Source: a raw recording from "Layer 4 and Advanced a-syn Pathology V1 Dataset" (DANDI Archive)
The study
Alpha-synuclein preformed fibrils, which seed Lewy-like aggregates, were injected into mouse primary visual cortex (V1). Neuronal calcium was then imaged in vivo, in layer 4 at 3-6 months and, in Thy1-jRGECO1a mice, at an advanced stage of 11-13 months.

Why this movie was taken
It is one of many runs, not chosen for its content. It shows V1 of live Thy1-jRGECO1a mouse 1214, 11 months after injection; whether fibrils or control is not stated. The run is labelled DG, read as drifting gratings; stimulus times are not stored. Two-photon imaging of jRGECO1a, a red calcium indicator in excitatory neurons, brightens with firing and does not label aggregates. Left: fluorescence, fixed contrast. Right: dF/F in the same field against each pixel's 30th percentile, black 0% to white +107%; fine speckle is noise, embossed edges are motion. The clip is 150 frames over 59.6 s, 0.4 s apart, from raw frames 205-804 of 1500 (10 Hz, 4 averaged per frame), rigidly aligned and smoothed in time and space, so brief or faint events are blurred. No bleaching correction; scale not recorded; view may be rotated or mirrored.

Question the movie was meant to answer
Which cells, if any, change in calcium signal during this run, when, and are changes shared across the field?

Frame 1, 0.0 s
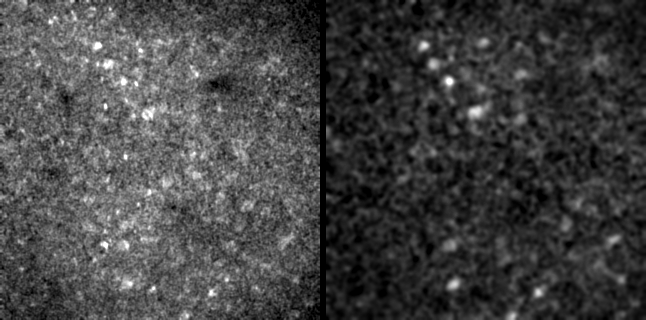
The filmed tissue is primary visual cortex in a live mouse, where excitatory neurons carrying jRGECO1a report their own firing. Spikes open voltage-gated calcium channels, calcium binds the sensor, and the soma brightens, then dims as pumps and buffers clear the calcium. In anaesthetized Thy1-jRGECO1a mice the signal halves in under 0.2 s after the last response peak (PMC6181368), so a soma that stays bright for a second or more is probably still spiking. In healthy mouse V1, many of these neurons prefer particular grating orientations or directions, and inhibition helps keep responses sparse, so successive gratings should recruit different subsets. Locomotion and arousal can instead raise activity across many cells. The wider study asks whether synuclein aggregation disturbs this balance, but this animal's treatment is unstated and aggregates are unlabelled.

At this moment a sparse set of neurons stands out on a raised background. A loose group is well above its own baseline in dF/F, one compact cell most strongly, and a few separate cells are elevated across the field from it. The tissue between them is also up, by about 16% dF/F at the median, so a field-wide component, probably neuropil, accompanies the selective one. One frame cannot show whether these signals are rising or decaying, or whether a grating drove them. Some small, constantly bright puncta may be sensor trapped in lysosomes, known in these mice (PMC6181368), or age-related lipofuscin, so brightness alone does not mean firing. The dark patches are probably blood vessels, which exclude the indicator.

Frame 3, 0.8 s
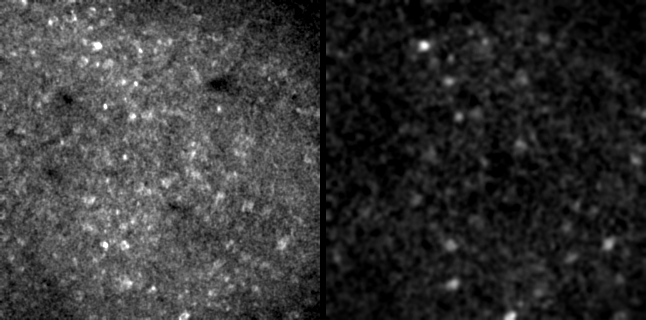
Most neurons in the loose group are returning toward baseline, so the first frame probably caught them late in their calcium transients. The most strongly elevated compact cell loses about half its dF/F by 0.8 s, the broader soma below it about two thirds, and one soma on the far side of the field more than half. Because the sensor itself can dim faster than this, the spread-out decline suggests spiking that tapers rather than stops at once, though the smoothing in time also slows the fall.

The cells are not falling together. The outermost neuron of the group brightens while its neighbours fade, and a cell at the field's edge stays high, consistent with continued firing. This favours cell-specific activity over a shared shutdown.

The tissue between somata dims too, from about 16% to 9% dF/F. Small constant spots keep almost the same contrast against their surroundings, so falling neuropil activity explains this better than a shift in depth.

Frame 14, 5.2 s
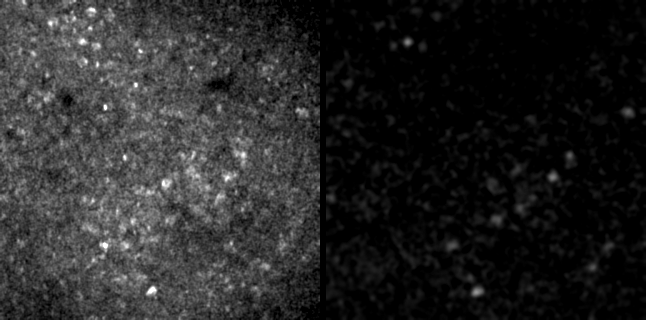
Two largely different sets of neurons fire in turn, separated by a lull. The cells active at 0.8 s fade, a few others flare briefly at about 1.6 s, and by 2.4 to 3.2 s nearly all somata are close to baseline. One cell then leads a new episode. Several more join at 3.6 s, and by 4.4 s a scattered band of neurons peaks together, including cells that had been quiet.

Such near-synchronous recruitment with silent cells in between fits shared input to a subset of neurons, perhaps a new grating, although a spontaneous or arousal-linked event is possible without stimulus times. The compact cell prominent at 0.8 s fires again at 3.6 s, then fades as its neighbour rises, so membership overlaps between episodes.

By 5.2 s most members have dropped sharply, probably as spiking slows and calcium is cleared. The tissue between somata brightens before the band, peaks at about 4.0 s and is back at baseline by 5.2 s. Small constant spots hold their contrast throughout, so this is probably a shared neuropil response rather than a depth shift; in mouse V1, moving gratings drive neuropil strongly and more reliably than nearby somata (PMC5519560).

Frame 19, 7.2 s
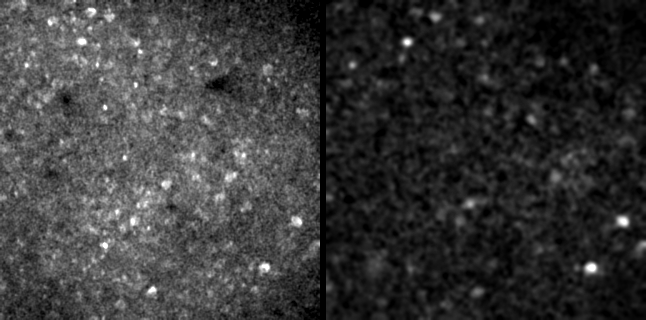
The network passes through a second lull and then enters a third episode carried mainly by a few neurons. By 6.0 s nearly every soma is at or near baseline, consistent with calcium clearance after the earlier band stopped firing strongly. From 6.8 s, two widely separated cells rise steeply. Both had shown weaker signals at 5.2 s, so they are reactivated. At 7.2 s another soma near the field's edge has joined them from near baseline, and several others brighten more weakly. Most of the band that peaked at 4.4 s stays low, so the active subset has changed again, as selective input such as a new grating could produce.

The tissue between somata also brightens from 6.4 s onward, after being at baseline at 6.0 s. Small constant spots keep nearly the same contrast through the dip and the rise, so shared dendritic and axonal activity is the likelier cause than movement in depth. The three strongest somata rise far above that background, so their firing is a separate, more selective signal.

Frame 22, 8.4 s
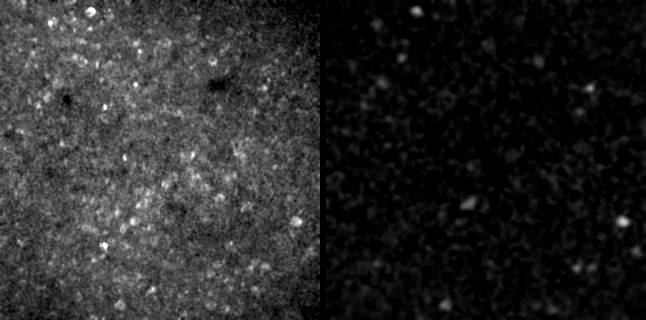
The third episode spreads across the field, then ends cell by cell. At 7.6 s about twice as many sites are strongly raised as at 7.2 s, in neurons scattered from one border to the other. Of the three dominant somata, one is already falling at 7.6 s and mostly gone by 8.0 s. The second holds through 7.6 s, drops to about half by 8.0 s and is faint by 8.4 s. The one near the field's edge stays strong through 8.0 s, dimming only at 8.4 s, which fits more prolonged spiking. Meanwhile other neurons join late: a mid-field cell peaks around 7.6 s, and a soma at the opposite end of the field climbs to its highest level by 8.0 s and stays elevated at 8.4 s. Such staggered timing points to cell-specific drive within a shared input, although unequal spike counts could also stretch some decays.

The tissue between somata is brightest around 7.2 to 7.6 s and darkens across the whole field by 8.4 s. Small constant spots keep their contrast, so shared neuropil activity probably falls, and a depth shift need not be invoked.

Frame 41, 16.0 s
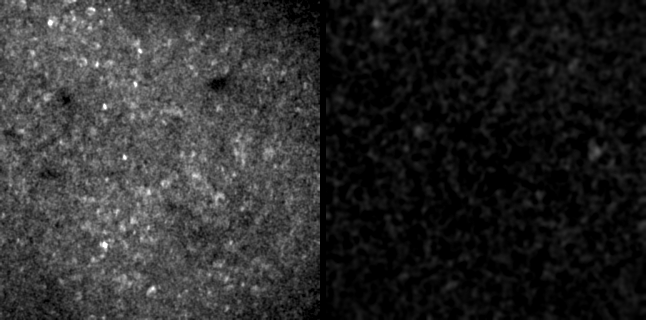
The third episode gives way to strong firing in one neuron, then the longest quiet stretch so far. By 9.6 s most cells active at 8.4 s have cleared their calcium, including the prominent soma near the edge, now only faint. A neighbour a short distance away, one of the two cells that led at 6.8 s, had faded by 8.4 s and now dominates the field again, probably after a burst of spikes. By 10.8 s it is nearly back to baseline, a fall fast enough to suggest that spiking stopped soon after 10.0 s.

From 10.8 to 16.0 s no comparable group appears. Two neurons flare briefly at 12.0 to 12.8 s. One soma at the opposite end is modestly raised from 12.8 s and lingers to 16.0 s, while another rises weakly near the edge from 14.8 s. A blank screen, a stimulus few of these cells prefer, or lower arousal could explain this lull.

The tissue between somata nevertheless keeps pulsing, with clear rises at 12.0 and around 16.0 s. With those at 4.0 and 7.6 s, these come close to 4 s apart, as repeated gratings driving neuropil could produce even when few somata respond.

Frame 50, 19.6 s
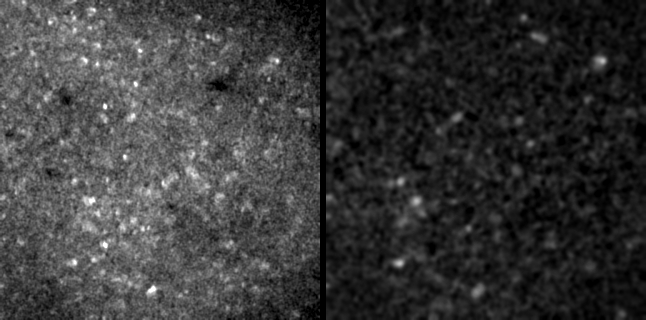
The network ends its long lull with a new shared episode, recruiting a scattered set of neurons within about a second. Before that, one soma near the field's edge, already faintly raised at 16.0 s, fires alone. It peaks around 17.2 to 17.6 s while nearly all other cells stay quiet, then fades, so its drive seems separate from what follows.

By 18.4 s several distant neurons begin rising, and by 19.2 s they stand high together with others that were still near baseline at 18.4 s. Overlapping onsets across the field suggest shared input to selected cells, perhaps a grating or a rise in arousal. By 19.6 s most dim, as expected if spiking slows and calcium clears, while one soma at the opposite edge is still brightening.

The tissue between somata also brightens from 18.4 s, possibly through neuropil activity. However, some cells look elongated or dark-edged, so motion may contribute to this and to the fastest losses.

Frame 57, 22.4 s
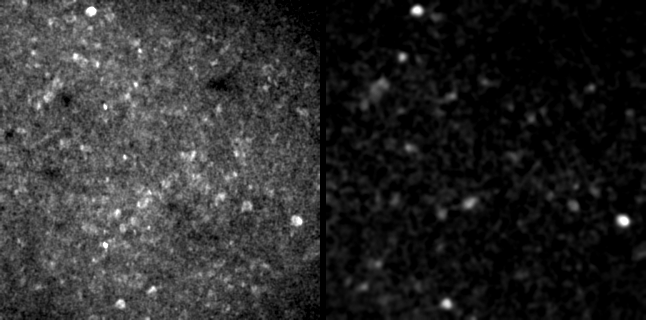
Activity passes from one set of neurons to another without the whole-field lull that separated earlier episodes, and both sets have fired before. By 20.0 s most cells active at 19.6 s are clearing their calcium, but one soma near the field's border keeps rising to 20.8 s. Meanwhile three neighbouring mid-field neurons climb together and peak around 20.8 s, then fade by 22.0 s as their spiking slows. These four belonged to the band that peaked at 4.4 s, and the whole active pattern resembles that one closely (r about 0.75).

A third, more dispersed set overlaps this decline. A soma at one edge, only faint at 20.8 s, is among the strongest by 21.6 s and stays high, consistent with sustained firing. A soma at another edge builds more gradually from 20.8 s, and a third brightens mainly after 21.6 s. All three fired in the wave at 7.6 to 8.0 s, and that pattern returns too (r about 0.66), including a diffuse patch beside a vessel. Two ensembles therefore recur in the same order, as repeated stimuli or recurrent circuitry could produce.

The tissue between somata darkens as the second set brightens, so a shared rise in background cannot explain its signals. Small constant spots hold their contrast, which argues against a depth shift.

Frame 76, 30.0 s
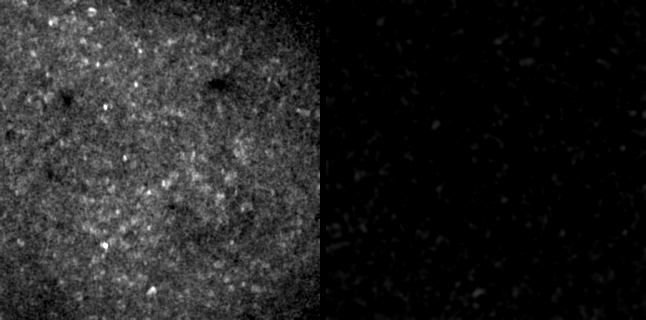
The overlapping sets of active neurons fall silent one by one, and the field enters a long lull in which no soma fires as strongly as before. By 23.6 s two of the edge somata have lost about half their dF/F, while the third, at the opposite edge, stays strong and only becomes faint by 24.8 s. This fits later spiking in that cell before calcium clearance. A few other neurons are weakly raised at 24.8 s, but by 26.4 s almost all are near baseline.

At 27.6 to 28.0 s the tissue between somata brightens across the field with little somatic firing. Small constant spots keep their contrast, so weak shared neuropil input is likelier than a depth shift. The rise also falls about 4 s after a smaller one at 23.6 s and 8 s after the peak at 20.0 s, continuing the earlier spacing. At 28.8 s a few scattered cells rise modestly, and several belong to the band that fired at 4.4 and 20.8 s, so this looks like a faint replay of that ensemble (r about 0.5). By 30.0 s both have subsided. Several small puncta remain bright without raised dF/F, supporting the earlier suggestion that their brightness is not firing.

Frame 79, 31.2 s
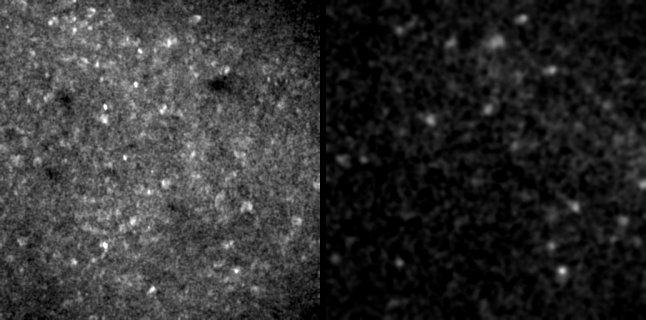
The network leaves its long lull and starts a new shared episode, with neurons joining over about 0.8 s. One soma leads at 30.4 s while nearly all others are still near baseline. By 30.8 s it is stronger, and several distant cells have begun to rise, including one beside the large vessel. By 31.2 s more somata have joined across the field, and a cell near the opposite border, only modestly raised 0.4 s earlier, is now among the strongest. The cell beside the vessel has already levelled off, so the neurons differ in when they receive drive or in how long they spike. Staggered but overlapping onsets again fit shared input to a selected subset, perhaps a grating or arousal.

The tissue between somata brightens steadily too, plausibly from neuropil activity. Several constantly bright puncta keep their place and brightness, which argues against a large depth shift, though a small one could add to the diffuse rise.

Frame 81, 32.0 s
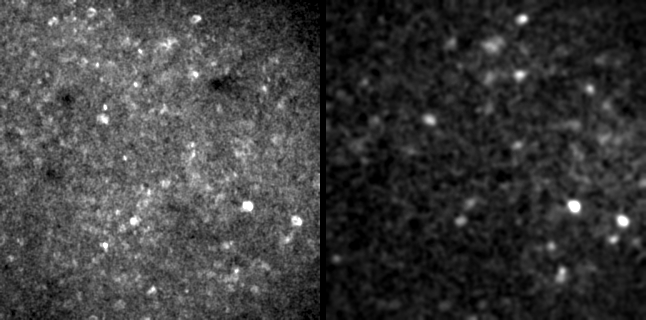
The shared episode strengthens, and its lead passes to two neighbouring neurons near the field's edge. Both were only modestly raised at 31.2 s. One rises steeply by 31.6 s with the other close behind, and by 32.0 s both reach the top of the dF/F range, which suggests repeated spiking adding calcium faster than it is cleared. The display tops out there, so their true peaks are higher or later than can be read.

Other members follow their own timing. A distant mid-field soma and one at the far border strengthen mainly by 32.0 s, while two cells near the large vessel emerge at 31.6 s and keep rising. The vessel-side cell active at 31.2 s loses much of its signal by 31.6 s, and the soma near the opposite border, strongest at 31.6 s, starts to dim by 32.0 s. Any shared input therefore drives cells unequally.

The tissue between somata brightens further and peaks at 32.0 s. Small constant spots below the display ceiling keep their contrast; only the brightest puncta seem to weaken, because they are already clipped while their surroundings brighten. Shared neuropil activity therefore explains the rise better than a depth shift.

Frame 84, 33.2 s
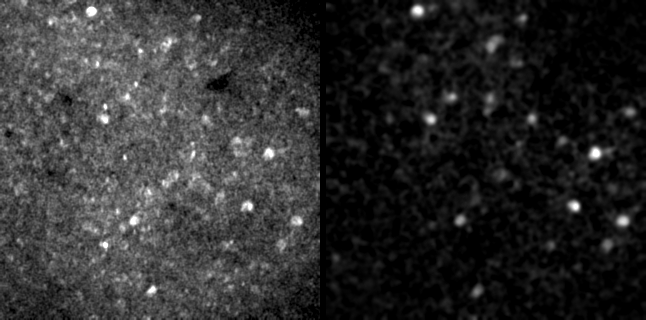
The shared episode passes to new neurons while its two leaders begin to clear their calcium. The leaders stay at the top of the dF/F range through 32.8 s and are dimmer by 33.2 s, the one closer to the border more so, which fits slowing spikes after prolonged firing. Two widely separated somata, near baseline at 32.0 s, climb through 32.4 s to become strong by 32.8 s and stay high, so they were probably recruited late by cell-specific drive. One is the edge soma that was also late to join around 8.0 and 22.4 s. Other early members are already leaving: a vessel-side cell and a soma near the far border fade by 32.8 s, while a mid-field soma stays active.

The tissue between somata darkens from 32.8 s as the newcomers brighten, so a shared background rise cannot explain them. Neuropil activity is probably falling. The large vessel looks sharper, but small constant spots change contrast by only a few percent, so any depth shift is too small to account for the newcomers.

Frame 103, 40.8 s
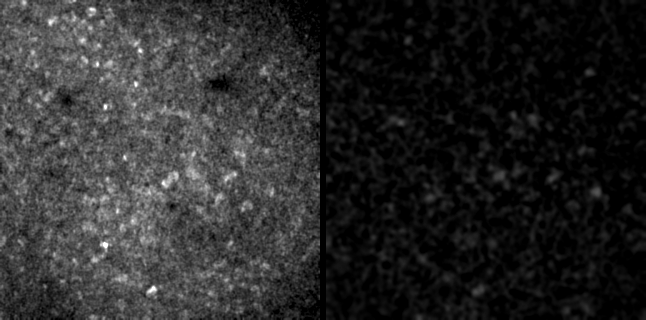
The large shared episode collapses into near silence, then a smaller, mostly different set of neurons fires. By 34.4 s most of the strongest somata have lost most of their dF/F, fitting calcium clearance after spiking stops, while the late-joining edge soma is still well raised and clears only by 35.2 s. A broad mid-field soma and one near the field's edge are newly raised, so recruitment has not quite ended, but by 35.6 s virtually every cell is at baseline.

One soma stays moderately raised from 36.0 to 38.4 s almost alone. Another near the border appears at 36.8 s, dips, and builds to 39.2 s, suggesting repeated spiking. Two neighbouring cells toward the same border are strong by 38.4 s, then weaken as two lower mid-field somata and several fainter cells join by 39.6 s. By 40.8 s nearly all are quiet. These staggered transients again fit selective drive, from a grating or spontaneous activity.

The tissue between somata dims to about 35.2 s, brightens in steps to 40.0 s and dims again. Small constant spots keep their contrast, so neuropil activity is the better explanation than focus. The peak at 40.0 s comes 8 s after that at 32.0 s, again a multiple of about 4 s.

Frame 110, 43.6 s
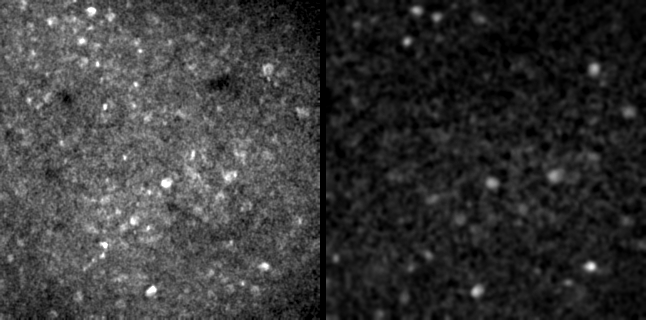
A new shared episode builds from near silence, but neurons join over more than two seconds, so the field is recruited as a relay rather than a single volley. One mid-field soma leads, rising at 41.2 s and staying strongest through 42.0 s. It then fades slowly and stays partly raised, so its spiking probably slows rather than stops. A small neighbouring cluster is brightest at 42.4 s and is mostly gone by 43.2 s, while two distant edge cells peak around 42.4 to 42.8 s and then decline at different rates. Newer recruits, including a soma toward the opposite edge and one near the large vessel, strengthen from 42.8 s and remain high. Several members, among them the mid-field leader, fired together at 4.4 and 20.8 s, so this is a partial return of that ensemble rather than a wholly new set.

A close mid-field pair shows the relay on a small scale. One member fires at 41.2 to 41.6 s and dims by 42.4 s, just as its partner, bright even at baseline, gains dF/F and peaks at 42.8 s. Constant brightness therefore does not exclude firing. The pair appears to merge into one rounder profile because activity moves from one cell to the other. The late diffuse brightening is probably neuropil activity, since small constant spots keep their contrast.

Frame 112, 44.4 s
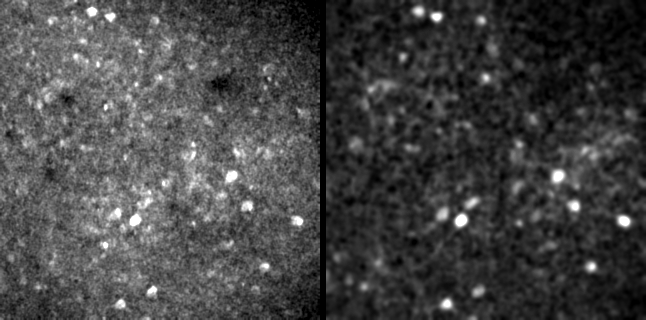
The relay tightens into a near-synchronous volley, the largest yet, as several neurons rise steeply together. A mid-field soma, only faintly raised at 43.6 s, and one near the field's edge become strong by 44.0 s, while a third, already moderately active, climbs beside them. All three are at or near the top of the dF/F range by 44.4 s, and two more somata, about half raised at 44.0 s, have joined them. The number of strongly raised sites roughly quadruples within 0.8 s. Probably these cells share a surge of input and fire repeatedly, so calcium enters faster than it is cleared. Several, including the edge soma, took part in the earlier waves at 7.6 and 22.4 s.

Other members leave: the soma near the large vessel is almost at baseline by 44.4 s, and the constantly bright mid-field soma that peaked at 42.8 s returns to its usual brightness, consistent with calcium clearance.

The tissue between somata reaches its highest level, patchily stronger near the leaders. Small constant spots below the display ceiling keep their contrast; only the brightest, clipped puncta seem to weaken against the brighter surround. This favours a strong neuropil response over a depth shift.

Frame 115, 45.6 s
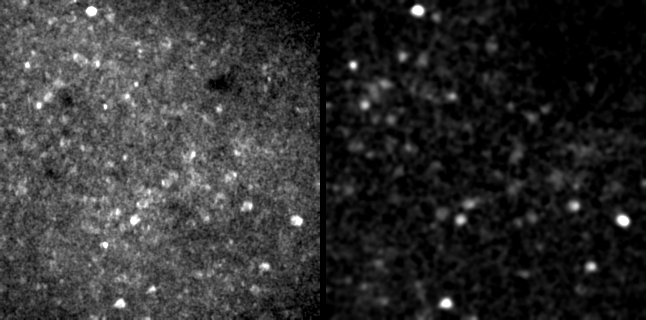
The volley reaches its widest extent at 44.8 s, then breaks up cell by cell. Somata newly strong at 44.8 to 45.2 s lie mostly in the part of the field opposite the leaders, and several, with the diffuse patch among them, were also active at 7.6 s, so they are recurring members rather than tissue revealed by movement. Meanwhile one mid-field leader is already falling at 44.8 s and well down by 45.2 s. A second stays at the top of the range through 45.2 s before declining, and a neighbour of the first holds just as long and dims by 45.6 s. In contrast, two somata at opposite borders and the leader near the field's edge remain at the top of the dF/F range, consistent with continued spiking. One of those border somata strengthens as its close neighbour, equally bright at 44.8 s, loses more than half its signal by 45.6 s, so even adjacent cells receive different drive or respond to it differently.

Tissue between somata darkens across the field by 45.6 s, and the patchy signal near the leaders fades too, as neuropil activity probably falls. Small constant spots keep their contrast, so a depth shift does not explain the losses.

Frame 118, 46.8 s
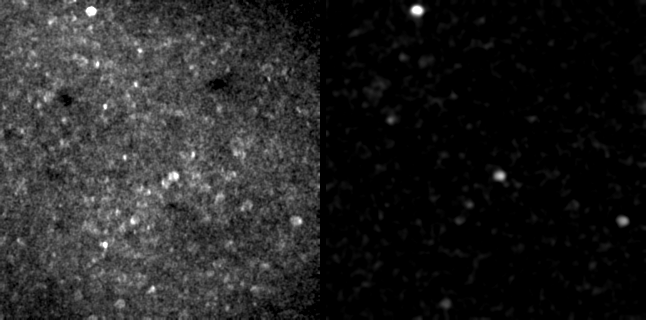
The volley ends as most of its neurons clear their calcium, while one cell keeps firing and another starts. Of the three somata still strong at 45.6 s, one border cell stays at the top of the dF/F range throughout, consistent with continued spiking. The leader near the field's edge dims from 46.4 s, and the soma at the opposite border falls earlier and is faint by 46.8 s. Because the sensor can dim in a fraction of a second, declines lasting this long suggest spiking that tapers at slightly different times in each cell.

Against this decline, a mid-field soma, barely raised at 46.0 s, climbs through 46.4 s and becomes one of the strongest by 46.8 s. Its closest neighbour, with which it exchanged activity at 41.6 to 42.8 s, gains little dF/F, so the new drive is probably cell-specific.

The compact somata that joined at 44.8 s fade over the same second as the rest of the volley, as the tissue between somata returns to baseline. Constant spots keep their contrast, so these are transients ending rather than cells lost from focus.

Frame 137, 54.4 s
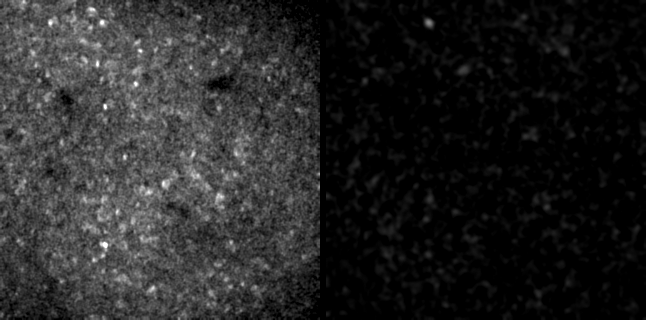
The network fires one more brief shared episode, then settles into another long lull. The border cell and the mid-field soma are still raised at 48.0 s, with a neighbour of the latter weakly active, but by 49.2 s they have cleared. The border soma is still visible in fluorescence, so calcium clearance explains its loss better than loss of focus.

By 49.2 s a largely new set has replaced them. Two neurons near that border cell dominate, one of them also active at 0.8 and 3.6 s, and several more across the field rise less. Most are near baseline by 50.4 s, so spiking was probably brief. Shared selective input, from a grating or spontaneous activity, fits this turnover.

A smaller response follows at 51.6 to 52.0 s in two cells on the opposite side, leaving only faint traces at 53.2 s. By 54.4 s one of the two dominant neurons from 49.2 s is modestly raised again, almost alone.

Tissue between somata brightens at 49.2 and 52.0 s and dims after each. Constant spots keep their contrast, so shared neuropil activity is the likelier cause.

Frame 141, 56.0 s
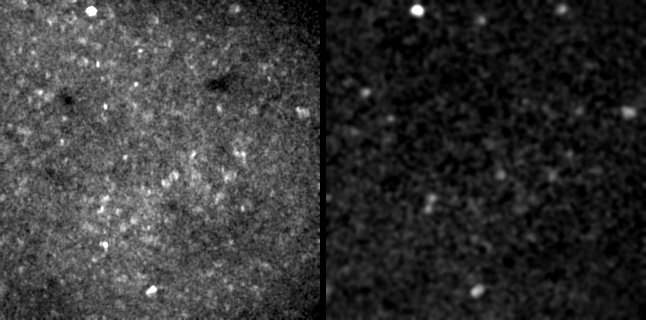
The network breaks its long lull with a new shared episode, recruiting scattered neurons over about a second. The lone cell raised at 54.4 s fades, while a mid-field soma starts rising at 54.8 s. By 55.2 s, three widely separated edge somata have joined. One climbs to the top of the dF/F range by 55.6 s and stays there at 56.0 s, probably through repeated spiking, whereas the other two rise only moderately.

Recruitment is still spreading. The mid-field leader's immediate neighbour joins at 55.6 s and matches it by 56.0 s, and cells near another border and beside a vessel also strengthen. These staggered onsets and unequal responses again fit shared but selective drive. Several members fired together at 20.8 and 42.0 s, and more weakly at 28.8 s, so the pattern is a partial return of a familiar ensemble.

Tissue between somata brightens too, peaking at 56.0 s. Small constant spots keep their contrast while a mid-field vessel loses its outline, so out-of-focus and neuropil fluorescence around the vessel probably rises, rather than the depth changing.

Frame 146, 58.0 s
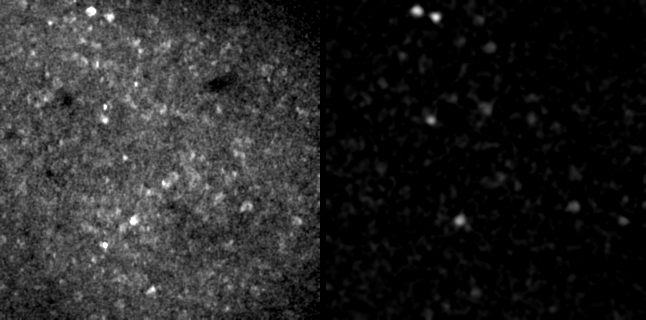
The shared episode gains a second wave of neurons, then ends as they clear their calcium at different rates. The edge leader stays at the top of the dF/F range while its close neighbour and three widely separated somata start rising at 56.4 s. All four are strong by 56.8 s and hold through 57.2 s, consistent with brief repeated spiking. These are cells from the 44.8 s volley, and the pattern also resembles those at 7.6 and 22.4 s (r about 0.6), so a second familiar ensemble follows the first within about a second. Meanwhile the mid-field pair fades and the opposite-edge soma weakens. A repeated stimulus order or a sequence built into the circuit could both produce this.

By 57.6 s two of the three distant newcomers drop sharply, while the leader's neighbour stays strong and another soma, beside a constant punctum, reaches its peak. By 58.0 s all are dimmer, probably as spiking slows.

Tissue between somata darkens from 57.2 s, probably with falling neuropil activity. Constant puncta and several fading somata remain visible in fluorescence, favouring calcium clearance over focus loss.

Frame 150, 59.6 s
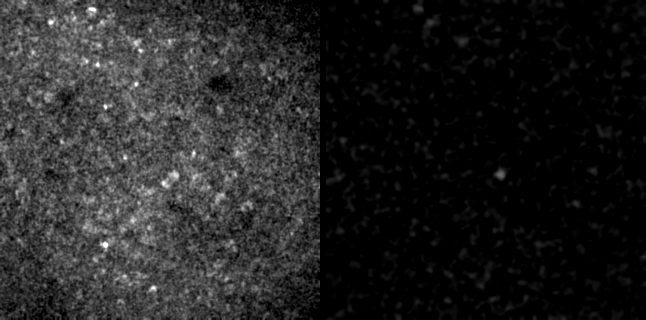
The last shared episode dies away while a single neuron fires against the decline. The soma beside the constant punctum is faint by 58.4 to 58.8 s. The edge leader's neighbour follows by 58.8 s, and the leader itself and a lower mid-field soma sink over about 1.2 s to near baseline. The sensor can dim faster than that in these mice, so declines this gradual fit spiking that tapers off, at different times in each cell, before clearance finishes the fall.

Meanwhile one member of a close mid-field pair rises from 58.4 s, peaks around 58.8 to 59.2 s and is only slightly dimmer at 59.6 s. Its partner gains only a weak signal, so the drive, or the response to it, differs between adjacent cells.

Tissue between somata is at baseline by 59.6 s, and the last frame is simply noisier. Across the clip, then, activity comes as shared but selective episodes separated by lulls. Two overlapping sets of neurons return repeatedly, and the tissue between somata brightens at intervals close to 4 s, which makes regularly timed gratings a probable driver of that background, although stimulus times are not stored.

